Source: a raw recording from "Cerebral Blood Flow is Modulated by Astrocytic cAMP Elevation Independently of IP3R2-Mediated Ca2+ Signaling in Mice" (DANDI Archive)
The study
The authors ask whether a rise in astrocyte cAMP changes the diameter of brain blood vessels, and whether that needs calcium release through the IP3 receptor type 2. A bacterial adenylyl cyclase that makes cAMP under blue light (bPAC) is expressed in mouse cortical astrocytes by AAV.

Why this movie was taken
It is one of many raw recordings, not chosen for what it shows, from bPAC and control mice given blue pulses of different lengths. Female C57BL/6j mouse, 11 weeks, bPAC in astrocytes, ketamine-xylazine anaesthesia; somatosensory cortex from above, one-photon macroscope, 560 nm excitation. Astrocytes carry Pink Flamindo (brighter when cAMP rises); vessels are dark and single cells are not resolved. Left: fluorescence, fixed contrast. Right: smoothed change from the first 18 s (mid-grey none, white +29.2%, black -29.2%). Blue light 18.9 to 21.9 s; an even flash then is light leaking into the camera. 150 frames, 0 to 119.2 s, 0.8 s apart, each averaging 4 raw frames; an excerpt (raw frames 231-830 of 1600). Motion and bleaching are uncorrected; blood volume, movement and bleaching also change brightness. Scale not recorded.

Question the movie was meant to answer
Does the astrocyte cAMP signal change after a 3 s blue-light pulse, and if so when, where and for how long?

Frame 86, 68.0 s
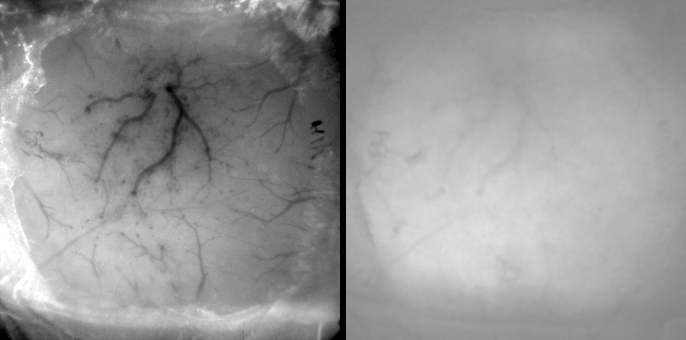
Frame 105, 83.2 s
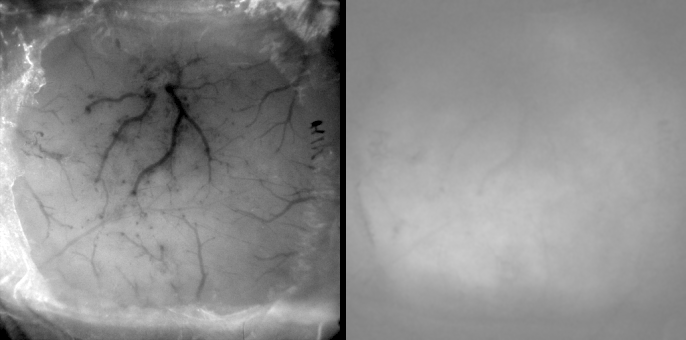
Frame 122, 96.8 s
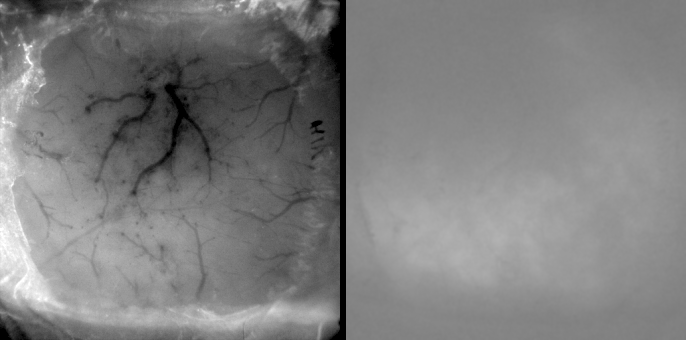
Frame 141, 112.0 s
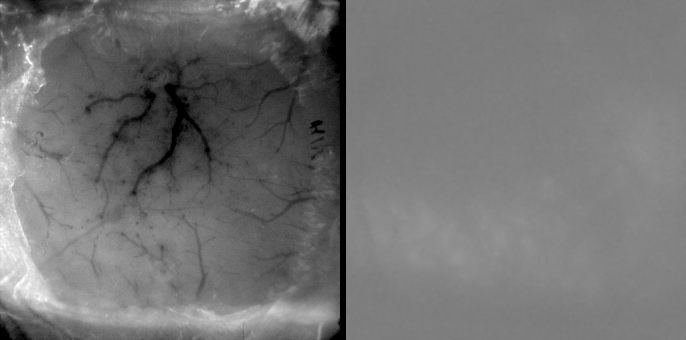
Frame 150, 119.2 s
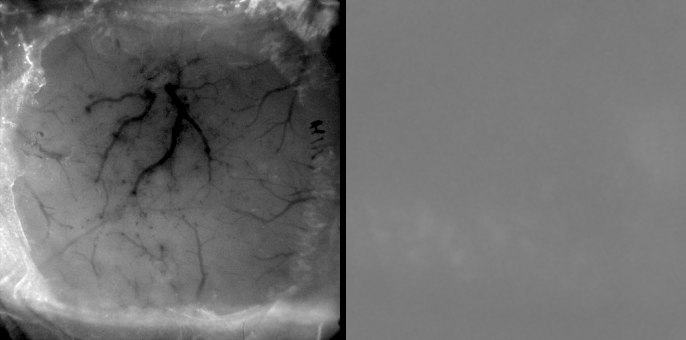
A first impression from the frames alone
The far-side patch recovers late although it rose least: its low rise may be optical dilution, not low cAMP. The frames from 96.8 to 119.2 s show this patch outlasting tissue that had risen more. If the sensor is near saturation, peak height reports the fraction of light coming from sensor rather than cAMP load, while recovery time does report cAMP load or clearance. Background fluorescence or overlying tissue would shrink the percentage rise without changing its timing. Thus the patch could hold as much cAMP as the strongest region, which the notes do not consider. Slower breakdown or longer synthesis there remain possible.

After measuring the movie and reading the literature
A weakly brightening brain patch fades late
A patch of mouse cortex that brightens only modestly after a blue flash is among the last places to fade; its low percentage rise may be diluted by background light, and its lateness is only partly explained by how much blue light it received.

The tests that would decide this could not be run: no clearly sub-saturating bPAC pulse, camera dark frame, sensor-free animal or tissue expression is available. The following is narrower.

After a blue flash, cortical astrocytes carrying the light-driven cyclase brighten and recover over about 100 s. A right-edge patch rises about 16% against 29% in the lower left, yet is among the last to fade, in 2 of 2 movies of this mouse. It is not the weakest responder, and its half-recovery (60.5 s) precedes that of the lower left (63.7 s); only the tail is later. At the same coordinates 0 of 2 other mice show it, although both have their strongest tissue left and longest-lasting tissue right. Two of two controls do not rise.

The reader proposed that height is diluted while timing reports cAMP. The best support comes from one mouse. A 1 s pulse, in register, reaches nearly the same height as 3 s, while the 3 s half-recovery is 14 s later in the patch. The sensor looks close to its ceiling there, so height says little about load. Raw increase against resting brightness suggests a large non-responding offset (about 3000 to 3500 units). Subtracting an assumed 3245 brings patch and lower left to 69% and 78%. The real pedestal is unknown, so dilution is inferred, and it may be instrumental.

Why the patch is late is less clear. Light leaking into the camera, a proxy for dose, predicts recovery better than height does in 3 of 3 bPAC mice given 3 s. But smooth gradients account for most of this: after detrending the link is 0.63, 0.10 and 0.65. A cAMP-free leak map from a control mouse tracks height better than recovery in 4 of 4 bPAC movies. Dose is therefore a likely but unproven contributor.

The patch also recovers about 5 s later than its leak predicts, in 2 of 2 movies; with the main leak estimate no other of 177 equal windows does as much. Its tail after 3 s is slow (21-29 s against 14-25 s elsewhere), favouring slow clearance. Against it, the tail after 1 s is ordinary and tripling the pulse adds no unusual delay. Local enzyme expression or misread light at the edge would also fit. Equal load with the strongest region is not shown: the early rise is intermediate (91% against 94% and 84%).

Averaging and smoothing cannot create the patch, but the excerpt ends before it fully recovers. Duration set by light dose is known in cultured cells with this sensor and enzyme (PMC5544736). The source paper could not be opened. What remains is a caution about reading raw percentage maps as cAMP maps, and a one-mouse residual.

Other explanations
1. Slower local clearance in the patch: about 20% as main cause, and not excluded. For: t25 residual after leak is about +5 s in both movies of this mouse, greater than all 177 other same-size windows for 3 of 4 leak estimates in the 3 s movie (1 of 177 matched it for the fourth) and for 4 of 4 in the 1 s movie; the 3 s terminal time constant is 21-29 s for baselines from -1 to -2.5%, against 14-25 s in five other areas. Against: terminal constant after 1 s is ordinary (11.4 s vs 10.4-14.0 s), and the added delay of 3 s over 1 s is not longer (t50 14.0 s vs 15.1 just below and 18.0 bottom-left; t25 23.1 vs 22.4 and 25.2).
2. More bPAC locally, or leak under-reading dose at the window edge: about 20% as main cause; would give the same residual. Needs fixed-tissue expression. A mixture of lightly and heavily loaded cells could also stretch the tail.
3. Bleaching, drift, focus: <5%.
4. Blood volume: cannot be excluded for the last 1%; no reference channel.
5. Longer synthesis: untested.

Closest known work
Nearest: PMC5544736 (passages opened), Pink Flamindo with bPAC in HeLa cells: peak and duration depend on blue-light duration; sensor saturates about 2.5-fold under drugs. Same: dose-set duration, saturation. Differs: cultured cells, background-subtracted, no cortex map. Left as new: only the in vivo spatial separation of height and duration in raw wide-field data, and a one-mouse late residual.
PMC8522238 (passages opened): bPAC/PACmn in neurons; longer pulses give larger, longer currents and amplitude saturates; channel readout, no spatial map. PMC6981284 (passages opened): astrocyte Pink Flamindo in vivo, noradrenaline-driven; no bPAC. PMC10487464 (passages opened): blue LED on thinned skull (3 s, 3 mW), calcium and vessels, not cAMP. PMC4526808 (passages opened): cAMP tool review; nothing on this in the passages.

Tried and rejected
Leak map of the 1 s movie: unusable, since cAMP rises during and after the flash. Leak map of the third mouse: many pixels clipped, masked. Frame 26 of the 1 s movie: may contain part of the flash; frame 27 used. First control as drift map: has a step early in the recording. My earlier reading that dose alone explains recovery: narrowed after detrending and the control leak map. My earlier statement that slow clearance is not favoured: withdrawn; evidence is mixed. Could not be run: sub-saturating bPAC pulse, camera dark frame, sensor-free background, fixed-tissue expression.

